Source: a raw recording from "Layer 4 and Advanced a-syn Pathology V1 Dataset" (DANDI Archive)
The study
The authors injected alpha-synuclein preformed fibrils, which seed Lewy-like aggregates, into mouse primary visual cortex (V1) and imaged neuronal calcium there in vivo, in layer 4 at 3-6 months after injection and in another mouse line at a later stage.

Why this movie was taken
It is one of many runs, spontaneous or with visual stimulation, collected to follow neuronal activity after injection; it was not chosen for what it shows. It is a spontaneous run in live Scnn1a-Cre:GCaMP8s mouse 1085, 6 months after injection. The file does not say whether this mouse got fibrils or was a control. Two-photon imaging of one plane; GCaMP8s, mainly in layer 4 excitatory neurons, brightens when they fire and does not label aggregates. Left: fluorescence, fixed contrast. Right: same field, dF/F above each pixel's 30th percentile in this clip, black 0% to white +63%; fine speckle is noise, embossed edges are tissue motion. Clip of 59.6 s (raw frames 2246-2845 of 3000, 10 per s); 4 raw frames are averaged per frame, 0.4 s apart, so faster events are blurred. Frames rigidly aligned (largest shift 2 px) and smoothed; bleaching not corrected. Scale not recorded; picture may be rotated or mirrored.

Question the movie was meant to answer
What spontaneous calcium activity, if any, do the labelled neurons show, where in the field, when, and is any of it shared between cells?

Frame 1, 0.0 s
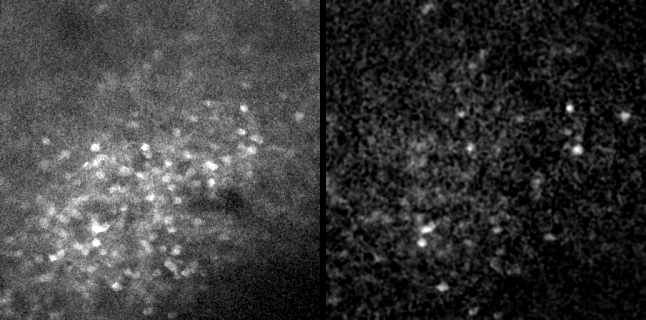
Layer 4 excitatory neurons in mouse V1 normally receive visual input from the thalamus, excite one another locally and pass activity on to other layers. Without a stimulus they still fire, driven by ongoing thalamic and cortical input that varies with arousal. Each spike opens voltage-gated calcium channels, and GCaMP8s turns the calcium entry into a brightening that outlasts the spike, so a 0.4 s average reports recent firing rather than single spikes. This run probes whether such firing is sparse and private to single cells or shared, in a mouse whose fibril or control status is unknown.

The network starts in a sparsely active state. Well over a hundred GCaMP-positive cell bodies crowd into one patch amid diffuse fluorescence, probably neuropil and out-of-focus cells, yet only about ten stand clearly above their own baseline. These include two adjacent sites within the dense patch, a small group at one flank and an outlying cell beyond it. Many bright somata show little dF/F, so their resting brightness probably reflects indicator level or steady calcium more than current firing. Faint, diffuse dF/F among the patch cells could be weak neuropil activity or slow baseline drift. One frame cannot show whether the active cells began together.

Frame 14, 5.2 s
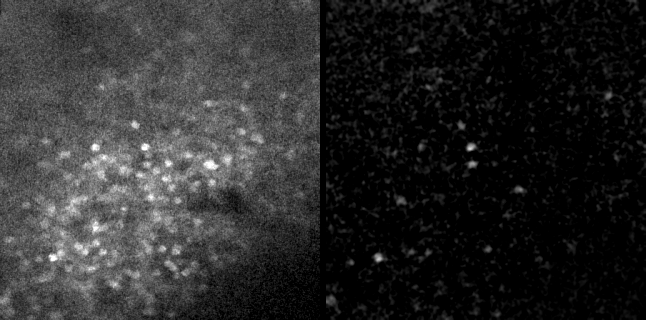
The layer 4 network stays sparse, but the set of active neurons turns over within seconds, as expected if brief spike bursts arise in different cells at different times. The flank group and its outlying neighbour fade within about 2.5 s, and the two adjacent sites in the patch decline more slowly, perhaps through continued firing. Another patch neuron brightens sharply by 0.8 s and is largely dim by 3.6 s, when a cell beside it has risen. One of the initially active neurons fades, then brightens again from 4.0 to 5.2 s alongside two near neighbours and a distant cell in the lower patch. That overlap could reflect common input, but one loose coincidence could also be chance.

The diffuse signal falls by 2.0 s, is back at its starting level between 3.2 and 4.4 s and is almost gone by 5.2 s. This reversal argues against slow drift. The whole field, in and beyond the patch, rises and falls together while the cells keep their places and relative brightness, so shared neuropil activity or a change in collected light fits better than tissue moving through focus.

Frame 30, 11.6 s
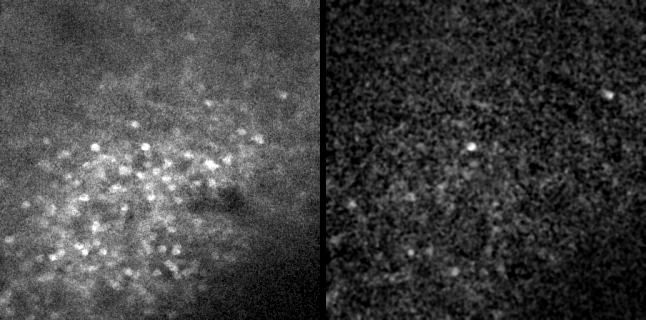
Layer 4 firing stays sparse, with small, overlapping bouts in neighbouring neurons that could share input, although no more cells are active at once than is usual in this network. The cells active at 5.2 s mostly fade by 6.4 s, although the lower of two adjacent patch cells is visible again at 7.2 s while its partner is dim. A second close pair, deeper in the patch, brightens at 6.8–7.2 s, is mostly quiet at 8.4 s, and stays modestly active afterwards. Several cells near it join weakly at 9.6 s, then two separated sites brighten strongly at 10.4 s and largely fade by 11.6 s. Recurrent excitation could help such a group fire together, but calcium imaging at this rate cannot show who leads.

At 11.6 s activity has moved elsewhere: one neuron active at 5.2 s, already returning at 10.0 s, fires strongly again, as does an outlying cell already rising at 10.4 s. Diffuse dF/F bottoms at 8.4 s, returns by 9.2 s, drops at 10.8 s and climbs again, within and beyond the patch, so it does not simply follow the cells.

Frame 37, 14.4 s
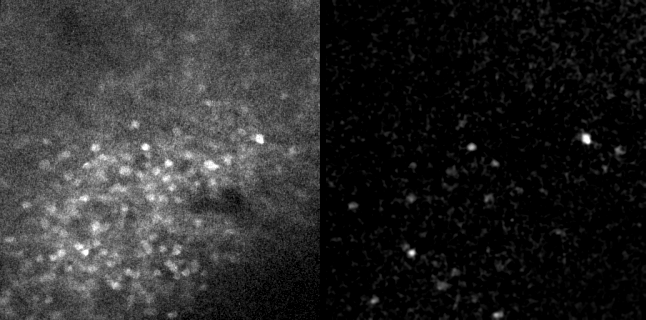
Layer 4 activity now combines sustained firing in a few neurons with staggered recruitment of others. The patch neuron that fired strongly at 11.6 s peaks at 12.0–12.4 s and stays clearly active through 14.0 s; GCaMP8s normally decays faster than this, so it probably kept spiking. The outlying cell instead fades over the same period. A lower patch neuron brightens, wavers, then strengthens by 13.6–14.0 s and holds.

By 13.6 s several cells near the sustained neuron and three sites toward the patch's lower edge are also active. Many remain visible at 14.0 s as the diffuse signal falls, so background alone cannot explain them; shared input is plausible. A flank neuron then brightens abruptly at 14.0 s and stays strong, joining later than the rest.

Diffuse dF/F peaks at 12.0 s, dips, recovers at 13.6 s and nearly vanishes by 14.4 s, even far from the patch. At 12.0 s the cells keep their positions and relative brightness, so that rise does not require a focus shift; shared neuropil activity or a change in collected light could produce it. A slight sideways movement does accompany 13.2–13.6 s and may colour the weakest cells then.

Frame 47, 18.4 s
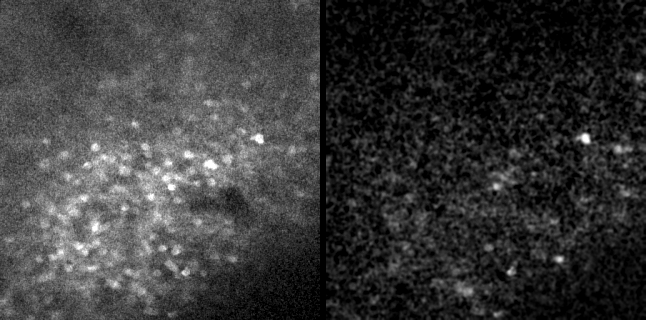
The layer 4 network falls into a brief lull, then a different set of neurons becomes active, so ongoing drive seems to come in episodes rather than steadily. The patch neuron that had stayed active since about 11.6 s fades by 15.6 s. The lower patch neuron declines more slowly, and the flank neuron dims until barely visible at 17.2 s. These gradual declines outlast the usual GCaMP8s decay after one burst, so firing probably tapered off. From 16.8 to 18.0 s only about five cells stand out, the quietest stretch so far.

The flank neuron leads the recovery, returning at 17.6 s and becoming strong again by 18.0 s. By 18.4 s its outlying neighbour, a small cluster deeper in the patch and several cells toward the lower edge are also active, consistent with shared input. Diffuse dF/F rises across most of the field at the same moment, after a briefer rise at 16.4 s mainly in and below the patch. The recruited neurons brighten by roughly 20–45% beyond their own surroundings, and the tissue does not visibly move, so the recruitment is probably real firing.

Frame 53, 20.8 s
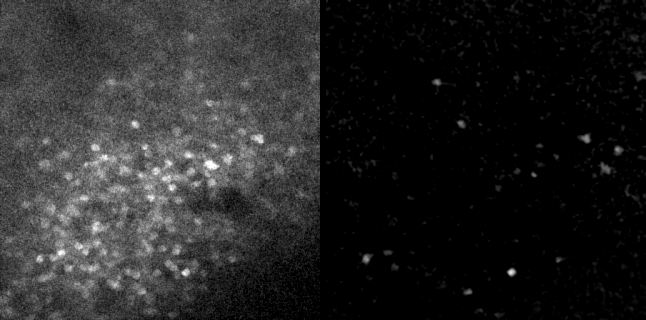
The layer 4 episode that began after the lull continues as a shared active period, with neurons joining and leaving at different times. The deeper cluster peaks at 18.8 s and is nearly gone by 20.4 s. Three widely spaced neurons along the patch's lower side instead build to strong signals by 19.6 s, and a fourth on the vessel side is active with them from 18.4 s. That build-up suggests repeated spiking, and their overlap across the patch fits common thalamic or cortical drive better than purely local excitation, although coincidence remains possible. The flank neuron and its outlying neighbour stay active throughout, holding steady until 20.4 s.

At 20.8 s most of these cells look dimmer, and diffuse dF/F has collapsed across the whole field by about a tenth of its light within 1 s. Measured against their own surroundings the lower neurons and the flank pair have hardly weakened, so the episode has not ended: about eighteen cells still stand out. One lower neuron is the brightest, and a flank neighbour and a cell above the patch have joined since 20.0 s. Their persistence against the dark surround makes firing secure.

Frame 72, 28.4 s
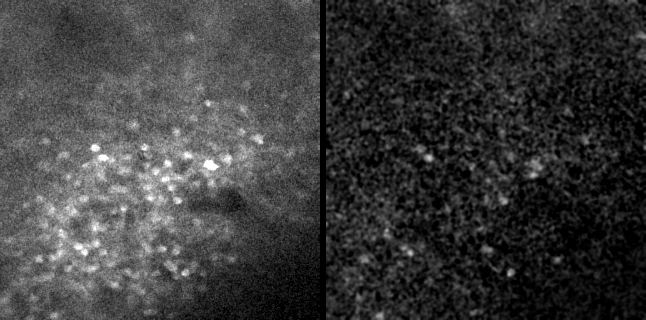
Layer 4 firing lingers in the patch's lower side as the flank falls quiet, so the shared period dissolves gradually instead of ending at once. The flank group and the cell above the patch fade over about 2–4 s. The lower neurons recruited at 18.4–18.8 s instead stay elevated together: three hold until about 25.6 s or later, and the brightest remains above its surroundings to 28.4 s. Its signal dips at 22.0 s, peaks again at 23.6 s and falls to a lower plateau, which points to repeated spiking more than slow calcium clearance.

These cells are spread widely along the lower patch, so persistent common input is a reasonable guess. A new lower-edge neuron joins from 22.4 s, another lower cell peaks near 25.2 s as the vessel-side member of the group reaches its own peak, and a deeper patch cell stands out at 26.0 s, so recruitment is still staggered.

By 28.4 s a close pair in the upper patch and another in the lower patch have newly brightened. Diffuse dF/F is also high well beyond the patch, and the weaker pair is hard to separate from that background.

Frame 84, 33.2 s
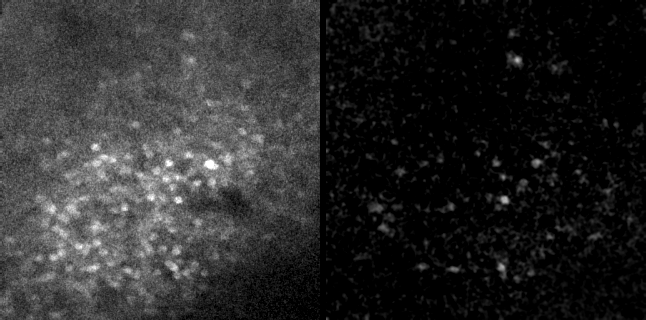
The layer 4 network enters another shared active period, with neurons recruited in sequence over about 2 s. The two pairs noted at 28.4 s remain visible through 30.0 s despite a dip in the diffuse signal, so firing explains them better than a focus shift.

A mid-patch neuron starts by 28.8–29.2 s, and two close neighbours near the probable vessel join by 30.0 s. A lower-edge neuron fires strongly at 30.8 s, while a local group on the side away from the vessel builds to a peak near 31.2–32.0 s. Another cell by the vessel brightens then and outlasts most others. Common drive plus local excitation could produce this spread, but the order does not prove transmission between cells.

The tissue image departs most from its usual pattern between 30.8 and 32.0 s, with small displacements, so movement or a plane change may inflate the brief, clustered members of this episode. The diffuse signal also stays high in the lower, vessel-side half while the upper field darkens, which could be regional neuropil firing or tilt. The mid-patch cell and the pair near the vessel, active beforehand, and the vessel cell still bright at 33.2 s are the secure ones. By then most others have faded, while an outlying neuron above the patch stands out.

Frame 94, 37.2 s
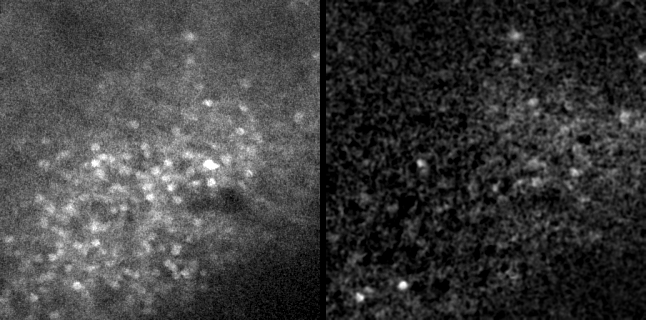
After the shared period, layer 4 returns to sparse, mostly private firing, with a few neurons active for seconds at a time. The cell by the probable vessel fades gradually and is weak by 36.0 s. An upper-patch neuron is already bright at 34.0 s, stays strong through 36.4 s and weakens by 37.2 s, so it probably spiked repeatedly. A lower-edge neuron starts faintly at 34.8–35.2 s and is strong from 36.0 s. At 36.0 s the surround is nearly dark, making these two the most secure firing. In the outlying pair above the patch the nearer cell dims as the farther one, joining from about 33.6 s, becomes the brighter, so their firing is not locked together.

By 37.2 s another lower-edge cell has joined, and several cells on the vessel side and beyond brighten together. Renewed common input could do this, but diffuse dF/F rises mainly on that side and the tissue moves slightly at 36.4–37.2 s, so motion may be revealing some of them. The dark spot among them is the flank neuron that fired at 14–22 s, now quiet and below its own baseline while its surroundings brighten.

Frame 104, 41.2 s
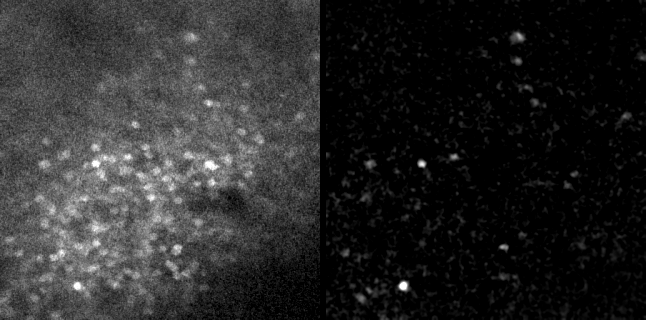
Layer 4 builds another small shared episode on top of firing that persists in one neuron. The lower-edge neuron that became strong at 36.0 s stays bright through 41.2 s and is still climbing, long past the usual GCaMP8s decay after one burst, so it probably kept spiking while its neighbour faded. The upper-patch neuron dips at 38.0 s, then recovers strongly by 39.2 s, which implies renewed firing. A neighbour on one side of it joins by 40.0 s and one on the other is clear by 40.4 s; several lower-patch cells are active then too. Shared input, perhaps with local excitation, could recruit this spread-out set, although the number of active cells is only slightly above its usual level.

Of the vessel-side cells seen at 37.2 s, one peaks at 38.0–39.2 s and clearly fired, but most others vanish quickly, which favours motion for those. In the outlying pair the farther cell roughly doubles by 39.2 s while the nearer one stays level, again suggesting partly separate drive.

By 41.2 s diffuse dF/F has collapsed field-wide, probably exaggerating the dimming of the neighbours. The lower-edge and upper-patch neurons still stand out sharply.

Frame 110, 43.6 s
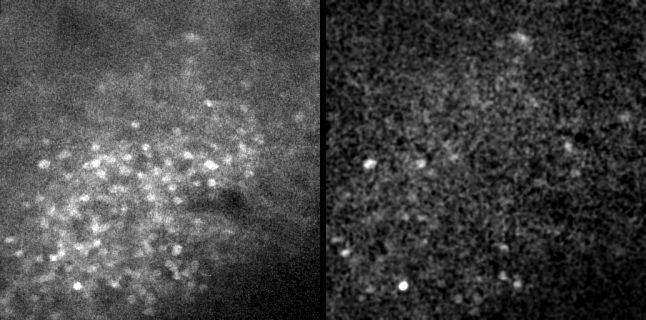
Activity moves between neurons of the upper patch while one lower-edge neuron keeps firing, so sustained activity here is a property of individual cells more than of the whole group. The lower-edge neuron stays bright throughout, now more than 7 s after becoming strong, which probably requires repeated spiking. The upper-patch neuron holds until 42.4 s, then dims over about 1 s. Its fading continues as diffuse dF/F rises, so falling background cannot explain it; its firing has probably slowed.

A cell at the patch's outer edge, faintly active beside it since before 41.2 s, brightens abruptly at 43.6 s, and another lower on that side strengthens too. A neuron above the probable vessel had already appeared at 43.2 s. Shared input could recruit these scattered cells; nothing shows that one drives another. Diffuse dF/F jumps field-wide at 43.6 s, but the cells neither move nor change their relative pattern, so motion is an unlikely cause. The jump adds to every cell's signal, so the weaker lower-patch sites remain uncertain.

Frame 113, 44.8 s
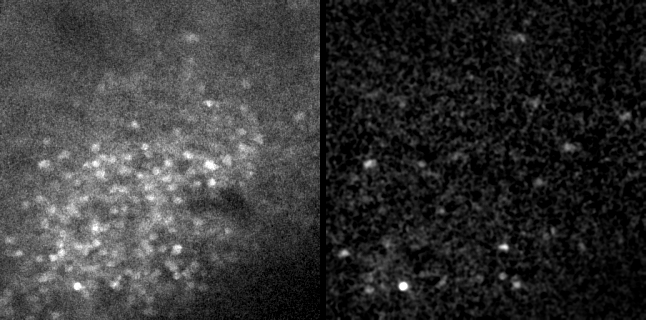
Layer 4 settles back into sparse activity, with firing confined to a few scattered neurons while the field-wide signal subsides. The long-active lower-edge neuron stays bright, now nearly 9 s after becoming strong, so it probably keeps spiking. The cell at the patch's outer edge dims only modestly after its abrupt onset, and the upper-patch neuron fades further.

A neuron on the lower, vessel-side part of the patch does the opposite: it strengthens from faint at 43.6 s to clear by 44.0–44.4 s and holds. Two neighbours below it weaken but remain visible. Diffuse dF/F falls to less than half by 44.8 s, so their persistence supports firing independent of the background. Local shared input is plausible, but their differing time courses argue against tight synchrony.

An outlying cell beyond the flank peaks at 44.0 s and then declines, while the neuron above the probable vessel dims at 44.4 s and returns weakly, too little to establish a second burst.

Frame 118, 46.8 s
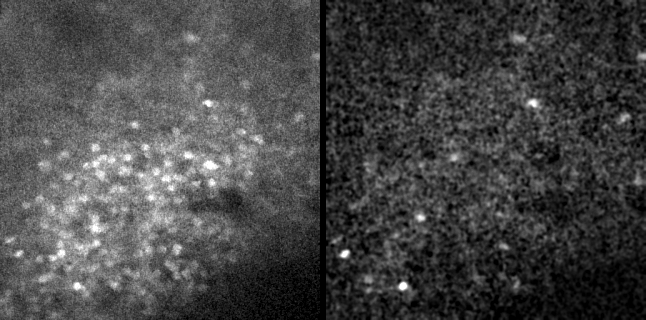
Layer 4 firing thins, then three separated neurons brighten while most earlier recruits stay dim, so this looks mainly like turnover of active cells. The lower, vessel-side neuron fades by 45.6 s along with the two below it, while the cell at the patch's outer edge dims more slowly and is nearly lost by 46.8 s. The lower-edge neuron stays bright throughout, now almost 11 s after becoming strong, probably through continued spiking that its neighbours do not share.

A neuron just above the patch reappears at 46.0 s and builds to a strong signal by 46.8 s, so its firing began before the background rose. A far-edge lower cell strengthens then too; it was among the recruits of 43.6–44.0 s and had only weakened in between, so this cell was recruited again. A lower-patch neuron brightens abruptly. Shared input could link these three. Diffuse dF/F jumps field-wide at 46.8 s, but the cells hold position and pattern, so motion is unlikely to have produced the onset. The dark patches near the probable vessel are brightly labelled somata that did not share the field's rise.

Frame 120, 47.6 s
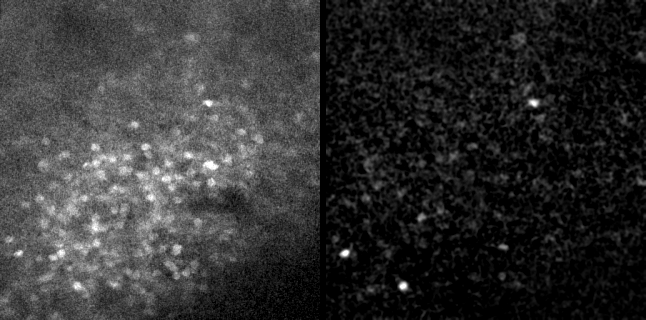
Layer 4 firing narrows to three widely separated neurons while briefer recruits drop out, so sustained and short-lived activity coexist without involving the whole patch. The neuron just above the patch and the far-edge lower cell stay bright as diffuse dF/F falls through 47.2 s to about a third of its peak by 47.6 s, so their activity does not depend on the field-wide jump at 46.8 s. The lower-edge neuron, active for over 11 s, also persists. Its raw fluorescence is about a tenth lower, but the whole field has dimmed by a similar amount, so its firing has not clearly eased.

The lower-patch neuron that appeared abruptly at 46.8 s is still clear at 47.2 s, then weaker at 47.6 s. That decay would fit a short burst, making motion unlikely as the cause of its onset. A close neighbour and a few upper-patch cells show faintly at 47.2 s and weaken at once, too little to establish shared recruitment.

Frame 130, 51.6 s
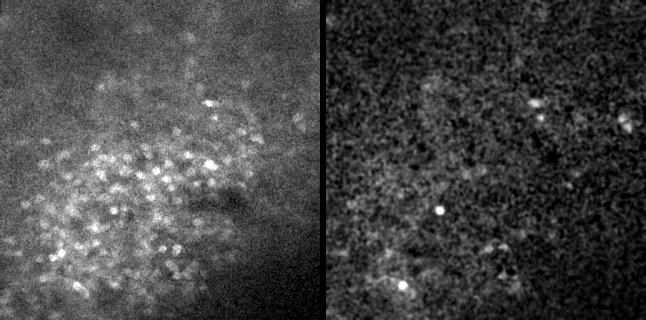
Layer 4 stays in its sparse mode, with sustained firing moving from one neuron to another while the long-active lower-edge neuron continues. A close neighbour of the briefly active lower-patch neuron is faint at 48.4 s, clear at 48.8 s and very bright by 49.6 s, then holds through 51.6 s. Its climb over about a second and its lasting plateau suggest repeated spiking. The far-edge lower cell fades over the same seconds, so the pair shows no common time course. The lower-edge neuron dips slightly near 49.6 s and recovers, still firing some 15 s after becoming strong, but it weakens at 51.6 s against a rising surround. At 50.4 s the diffuse signal almost vanishes, yet the new neuron and the lower-edge one remain bright, making their activity secure.

The neuron just above the patch weakens by 50.4 s, while an outlying group beyond the vessel side builds from about 50 s. At 51.6 s a close neighbour of the neuron above the patch brightens too. Diffuse dF/F jumps then, most strongly in the lower patch, but the cells hold their positions, so motion does not explain this recruitment.

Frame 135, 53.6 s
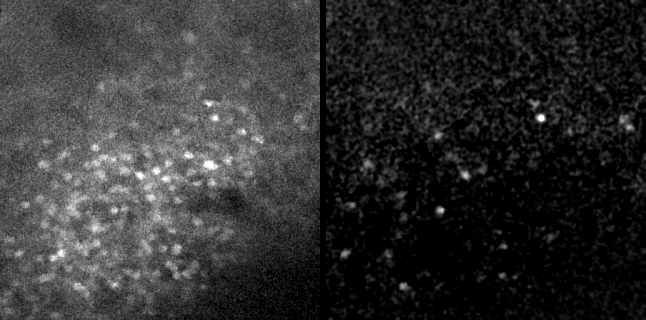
Layer 4's longest bout of firing eases while other neurons take over, so activity keeps turning over between cells. The lower-edge neuron has been weakening since 51.6 s and is down to about 35% above its surroundings by 53.6 s, roughly half its earlier level, more than 17 s after becoming strong. Its decline starts while diffuse dF/F is still rising, so its spiking has probably slowed, though not stopped. The recently sustained lower-patch neuron dips at 52.4 s, rebounds, then dims as the diffuse signal collapses, which may exaggerate its final drop.

Of the close pair above the patch, one fades after 52.4 s as the other strengthens and stays bright at 53.6 s, suggesting separate spike trains. The outlying group beyond the vessel side also persists, which supports real firing at 51.6 s.

A flank neuron, on the side away from the vessel, flares at 52.0 s and fades; a second follows at 52.4 s. Upper-patch cells appear at 52.4–52.8 s, two remaining visible against the dark background. This staggered recruitment could reflect loosely shared input, but not tight synchrony.

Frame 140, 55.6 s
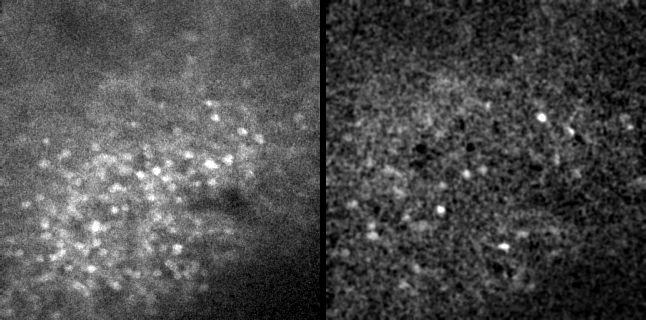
Layer 4 recruits a loose local group in the upper patch while neighbouring firing continues, which would fit input shared by part of the network. One upper-patch neuron stays active from 53.6 s. A close neighbour brightens by 54.4 s, a third cell appears at 54.8 s and soon fades, and a fourth, on the other side, follows at 55.2 s. Recurrent excitation could help, but their staggered onsets don't show who drives whom. The lower-patch neuron active since 48.8 s stays bright throughout, probably by repeated spiking, while the long-active lower-edge neuron sinks to its weakest level since it became strong.

Another lower cell flares at 54.8 s and then declines, like a short burst, and two adjacent cells near the patch's flank join at 55.2 s. A lower, vessel-side neuron builds from faint to strong by 55.6 s, rising before the diffuse signal jumps. The neuron above the patch dips at 54.8 s and recovers, partly with that background.

At 55.6 s dF/F rises field-wide and the tissue moves slightly, giving one outlying cell a dark edge and probably exaggerating the final brightening. The two dark upper-patch sites are neurons that were active in the first half minute and have stayed below their own baseline since about 51 s; the brighter surround only makes them obvious.

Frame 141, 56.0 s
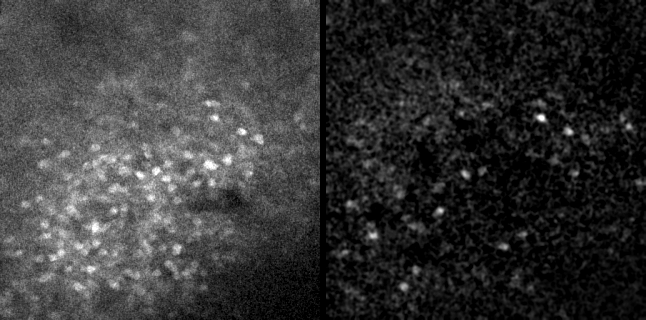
Layer 4 activity settles back to a scattered set of neurons, and several cells seen during the field-wide jump remain active without it. Diffuse dF/F collapses within 0.4 s, and the dark edge on the outlying cell largely disappears as the tissue returns to place. The two dark upper-patch sites only lose contrast against the darker surround; these previously active neurons are still below their baseline.

The neuron above the patch stays very bright and its outlying neighbour remains clear, so both probably were firing. The upper-patch neuron also persists, with its neighbour weaker. The sustained lower-patch neuron and the lower, vessel-side one dim but stay visible; the latter's sharp drop suggests that motion inflated its 55.6 s peak, although its earlier rise still supports firing.

Of the two adjacent flank cells, one holds while the other fades, so they do not share a tight time course. The long-active lower-edge neuron, at its weakest at 55.6 s, becomes clearer as the background falls, perhaps through new spiking, though one frame cannot establish a burst.

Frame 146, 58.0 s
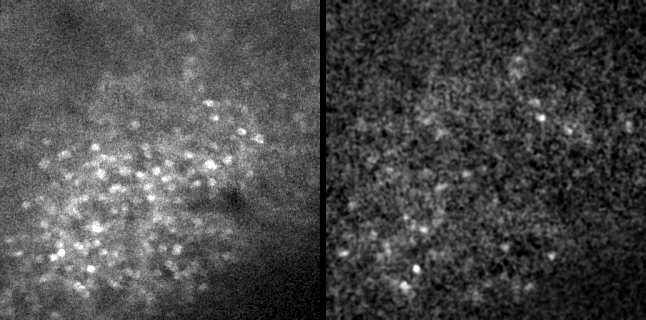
Layer 4 firing moves toward the patch's lower edge, which looks like continued turnover among small local subsets rather than a network-wide event. The lower-patch neuron active since 48.8 s stays bright at 56.4 s, then dims over about a second. A cell just below it builds from faint, peaks at 56.8 s and settles to a weaker signal lasting to 58.0 s, suggesting a burst followed by further spiking. Two lower-edge neurons strengthen together from 57.2 s: one is the long-active neuron, firing more strongly again after its low at 55.6 s, and the other is the cell that flared at 54.8 s. Both are clear by 57.6 s against a dark surround, so they probably fired before diffuse dF/F rises field-wide at 58.0 s. Their proximity and overlap fit shared input or local excitation, but one pairing could be chance.

Above the patch, the bright neuron dips around 57.2 s as its close partner appears, then recovers as the partner weakens, again favouring partly separate spike trains. Their outlying neighbour peaks at 56.8 s and fades. The lower, vessel-side cell's weak return coincides with the diffuse rise, so new firing there is unproven.

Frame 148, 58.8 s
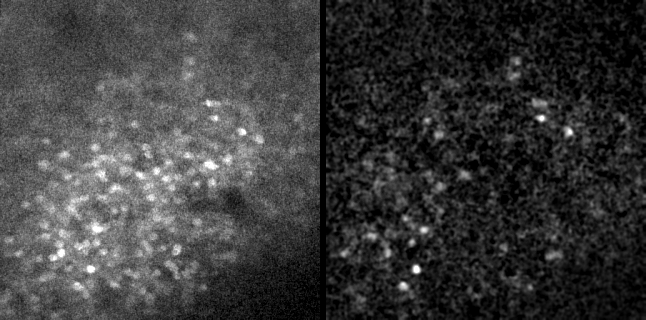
Layer 4 ends this stretch with a small, spatially scattered set of neurons firing, and the cells recruited before the 58.0 s diffuse rise outlast it. The two lower-edge neurons stay bright as dF/F falls field-wide by 58.8 s, so their firing is secure, and their continued overlap strengthens the case for shared input without proving it. Several neighbours farther into the lower patch also remain visible, two of them clearer by 58.4 s, which suggests modest local recruitment.

Above the patch, the bright neuron holds while its outlying neighbour, faded since 56.8 s, strengthens by 58.4 s and keeps its signal as the background drops, which implies a new burst. Two cells at the patch's upper margin persist weakly too. The lower, vessel-side cell stays faintly visible, making some real firing likelier than the last note allowed, but it looks smeared, as does the bright neuron's partner, so motion limits both readings.

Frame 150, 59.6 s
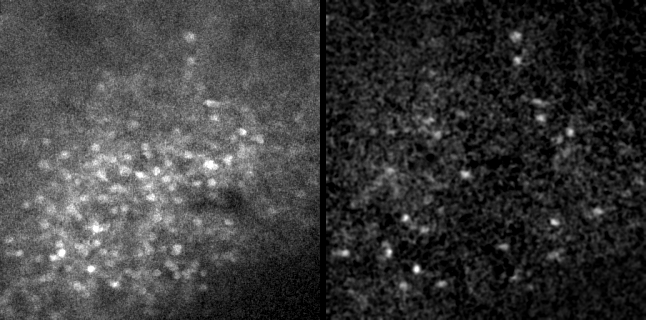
Layer 4 ends the clip with firing still scattered and the active set still turning over, though with about twenty cells standing out it is somewhat busier than for most of the minute. Within the lower patch, one neuron peaks at 59.2 s and fades by 59.6 s just as its close neighbour brightens, so their spike bursts are offset. The two lower-edge neurons now separate as well: one stays bright while the other, the long-active cell, dims without reaching its old resting level, weakening the case for tightly shared drive. The upper-patch neuron active at 53–56 s strengthens by 59.2 s and holds, probably through renewed spiking.

Above the patch, the bright neuron and its outlying neighbour decline. Farther out, two cells build together from 59.2 s while the nearest in their line fades, which fits input shared by only some of them. A vessel-side cell also rises over both frames. A far-edge cell and one beyond the vessel side are clearest only at 59.6 s, as diffuse dF/F rises slightly, so motion or background may contribute there. This run alone cannot link such turnover to pathology.

